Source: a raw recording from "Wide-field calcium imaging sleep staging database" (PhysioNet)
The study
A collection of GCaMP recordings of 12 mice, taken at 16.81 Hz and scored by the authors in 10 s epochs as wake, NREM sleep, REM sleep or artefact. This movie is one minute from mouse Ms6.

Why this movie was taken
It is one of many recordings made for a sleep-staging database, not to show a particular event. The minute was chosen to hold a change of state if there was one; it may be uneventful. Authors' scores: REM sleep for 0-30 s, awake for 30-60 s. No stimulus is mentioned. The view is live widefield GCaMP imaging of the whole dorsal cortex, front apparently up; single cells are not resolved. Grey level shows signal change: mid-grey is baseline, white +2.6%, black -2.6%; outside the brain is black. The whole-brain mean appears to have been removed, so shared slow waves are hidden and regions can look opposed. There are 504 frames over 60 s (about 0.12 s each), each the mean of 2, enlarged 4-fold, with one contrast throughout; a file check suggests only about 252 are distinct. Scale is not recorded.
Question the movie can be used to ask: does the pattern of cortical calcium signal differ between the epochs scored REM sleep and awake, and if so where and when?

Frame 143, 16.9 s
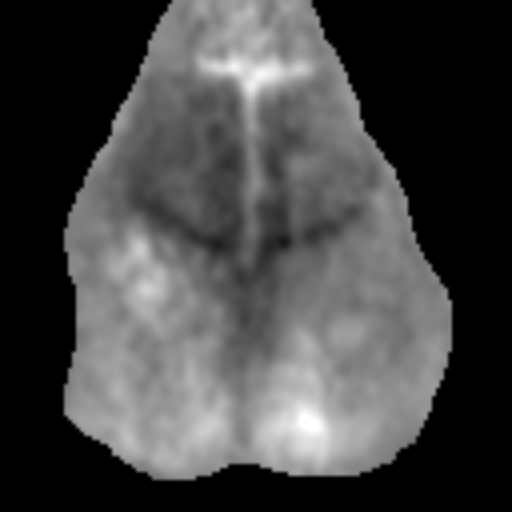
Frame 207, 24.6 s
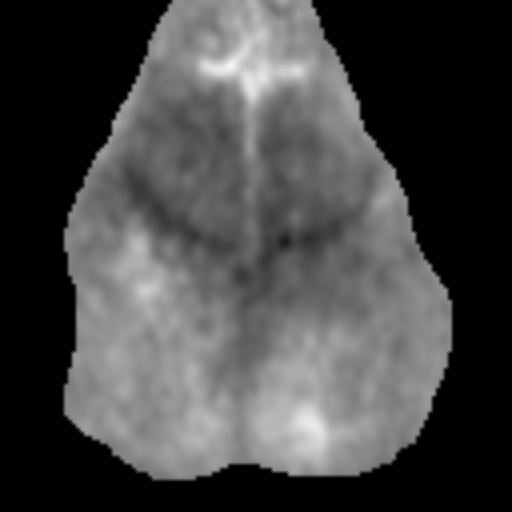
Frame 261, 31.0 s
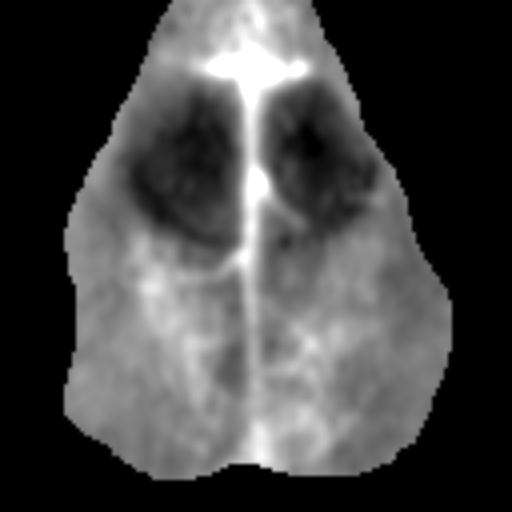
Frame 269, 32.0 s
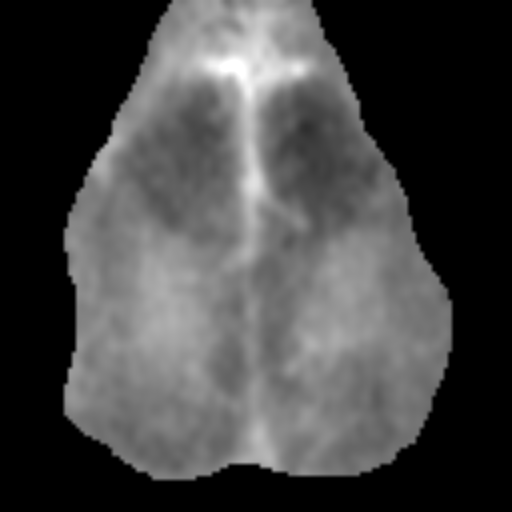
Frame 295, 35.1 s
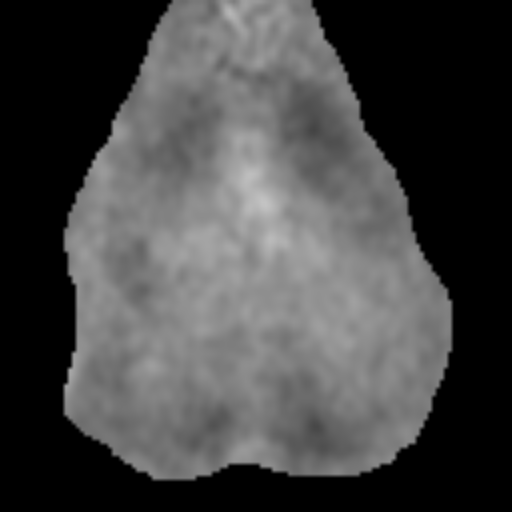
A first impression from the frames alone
The venous tree vanishes about 29 s, just before it becomes extremely bright, suggesting a hidden two-phase global event at the REM exit. Frames: the crossbar and anterior sinus are bright at 27.3 s, indistinguishable from the cortex at 29.0 s, and very bright by 30.8 s. The notes report the brightening but not the disappearance before it. Inference: if GCaMP-poor veins mirror the removed mean in reverse, cortex as a whole may have risen briefly near 29 s and then fallen below its REM level near 31 s. A global arousal burst followed by a trough would be invisible in this mean-subtracted movie. A blood-volume swing or a head shift could produce the same sequence.

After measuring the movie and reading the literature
Front brain veins fade, then brighten, near waking
Near the scored end of one REM sleep episode the front brain veins faded for about a second and then brightened strongly; similar swings occur away from REM endings, and the same mouse's other recorded REM ending showed no such fade in the midline vein, so one movie gives no good evidence for a hidden two-step brain event.

What cannot be tested comes first: the first reader's event needs the unsubtracted mean, which this record lacks, along with reflectance, EEG and EMG. The cause stays open.

What is seen is one event in one movie. In the last seconds scored as REM sleep the anterior sagittal sinus falls from about 1% above its flanks to 0.09% at 28.6 s, then climbs to 3.1% at 30.9 s. The frontal crossbar fades less completely, and the posterior sinus is simply dark until about 30 s. The whole picture loses contrast at the same moment (spatial SD 0.73 to 0.41%), and the cortical REM map fades with the crossbar (r = 0.79). The anterior sinus does not shift in the dip, but large frame steps at 31.0 s and an asymmetric posterior profile leave movement possible at the peak.

Is this a signature of leaving REM? In the midline vein the dip-then-surge is absent at 2 of 2 other REM exits. The other Ms6 exit only brightens, about ten seconds after the scored change. In the frontal vein 1 of 2 repeats it, Ms7, but that vein does so 7 times in its minute. Away from REM, all 6 anterior cycles in Ms6_fc10 fall further than this one and 1 of 6 rises further. Ms8, with no REM, has 2 of 3 that rise further.

Some measurements go against calling it ordinary. The final overshoot, 1.37%, is the largest of 14 anterior cycles in Ms6. Strict frontal cycles are 6 in Ms6_fc10 but 0 in Ms6_fc8. The surge resembles the generic vein map when measured from the dip (0.64) but little when measured from earlier REM (0.27). The bright patterns of the two Ms6 exits look alike as averages (0.91) but less so as changes (0.48). I therefore put the ordinary-swing reading at about 65%.

Processing could have produced the appearance. Subtracting a whole-brain mean makes a steady vein appear to swing whenever the rest changes; if the mean was regressed out per pixel, the vein need not mirror it at all. Averaging of 2 frames is too short to create a change lasting seconds. The minute was picked to hold a change of state, so nearness to the scored boundary, itself set on 10 s epochs, is partly selection.

The nearest known result is the reversal of REM blood volume within seconds of waking (PMC7758068); arteries constrict then, but venules showed no such dynamics (PMC9941497). What remains new is only the order of fade and brightening, once.

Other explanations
(a) Hidden whole-cortex calcium rise then fall, mirrored by veins (first reader): about 10%. The needed test, the unsubtracted mean, cannot be run. For: crossbar, anterior and mid sinus co-vary (0.88-0.96), the overshoot is unusual for Ms6. Against: posterior sinus opposes the anterior in both Ms6 REM movies (-0.49, -0.58) but goes with it in Ms6 NREM/wake (0.63, 0.71); mid/crossbar ratio changes from 0.77/1.67 to 1.34/1.38; no anterior dip at the 2 other REM exits. Changing flank cortex weakens the first two points. (b) Subtraction alone: see full report; a removed mean could create the apparent vein swing without any vein change, neural or haemodynamic in origin; not separable, and partly included in the best reading, about 15% as a separate cause. (c) Movement: about 10% as main cause; no shift of the anterior sinus in the dip, but the 31.0 s steps, posterior asymmetry and suture/crossbar centroid changes remain. (d) Saturation or repeated frames: excluded for the dip.

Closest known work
Nearest: PMC7758068 (opened, passages read): blood volume and arteriole dilation of REM reverse within seconds of waking in mice (Fig. 4E, G by text). Same: transition and time scale. Differs: haemoglobin over vibrissa cortex; no sinus and no dip-then-surge in the passages read. Left as new: only the order fade then brightening of front veins in a GCaMP movie, n = 1. PMC9941497 (opened): artery dilation in REM and constriction on awakening, not detected in venules. PMC9653484 (opened): calcium imaging of sleep, occipital REM pattern after regression of the global signal, large veins masked out. PMC12119086 (opened): GFP shows blood-driven fluorescence changes as large as activity signals and suspects the superior sagittal sinus; no sleep.

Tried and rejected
Vein trace as an inverted mean: unreliable. Duplicates and saturation: not responsible for the dip. My earlier statement that Ms7 has no cycles: withdrawn after re-drawing its ROI. The r = 0.91 between the Ms6 surge maps (0.89 outside veins) is of mean maps, which still hold REM pattern; as changes from pre-exit REM the match is 0.48 (0.27 outside veins), and with a different pair of baselines 0.28, so it is not used as proof of one event. The frontal ROI of Ms8_fc1 (18 strict cycles) is near the edge and not identified as a vein; not used.

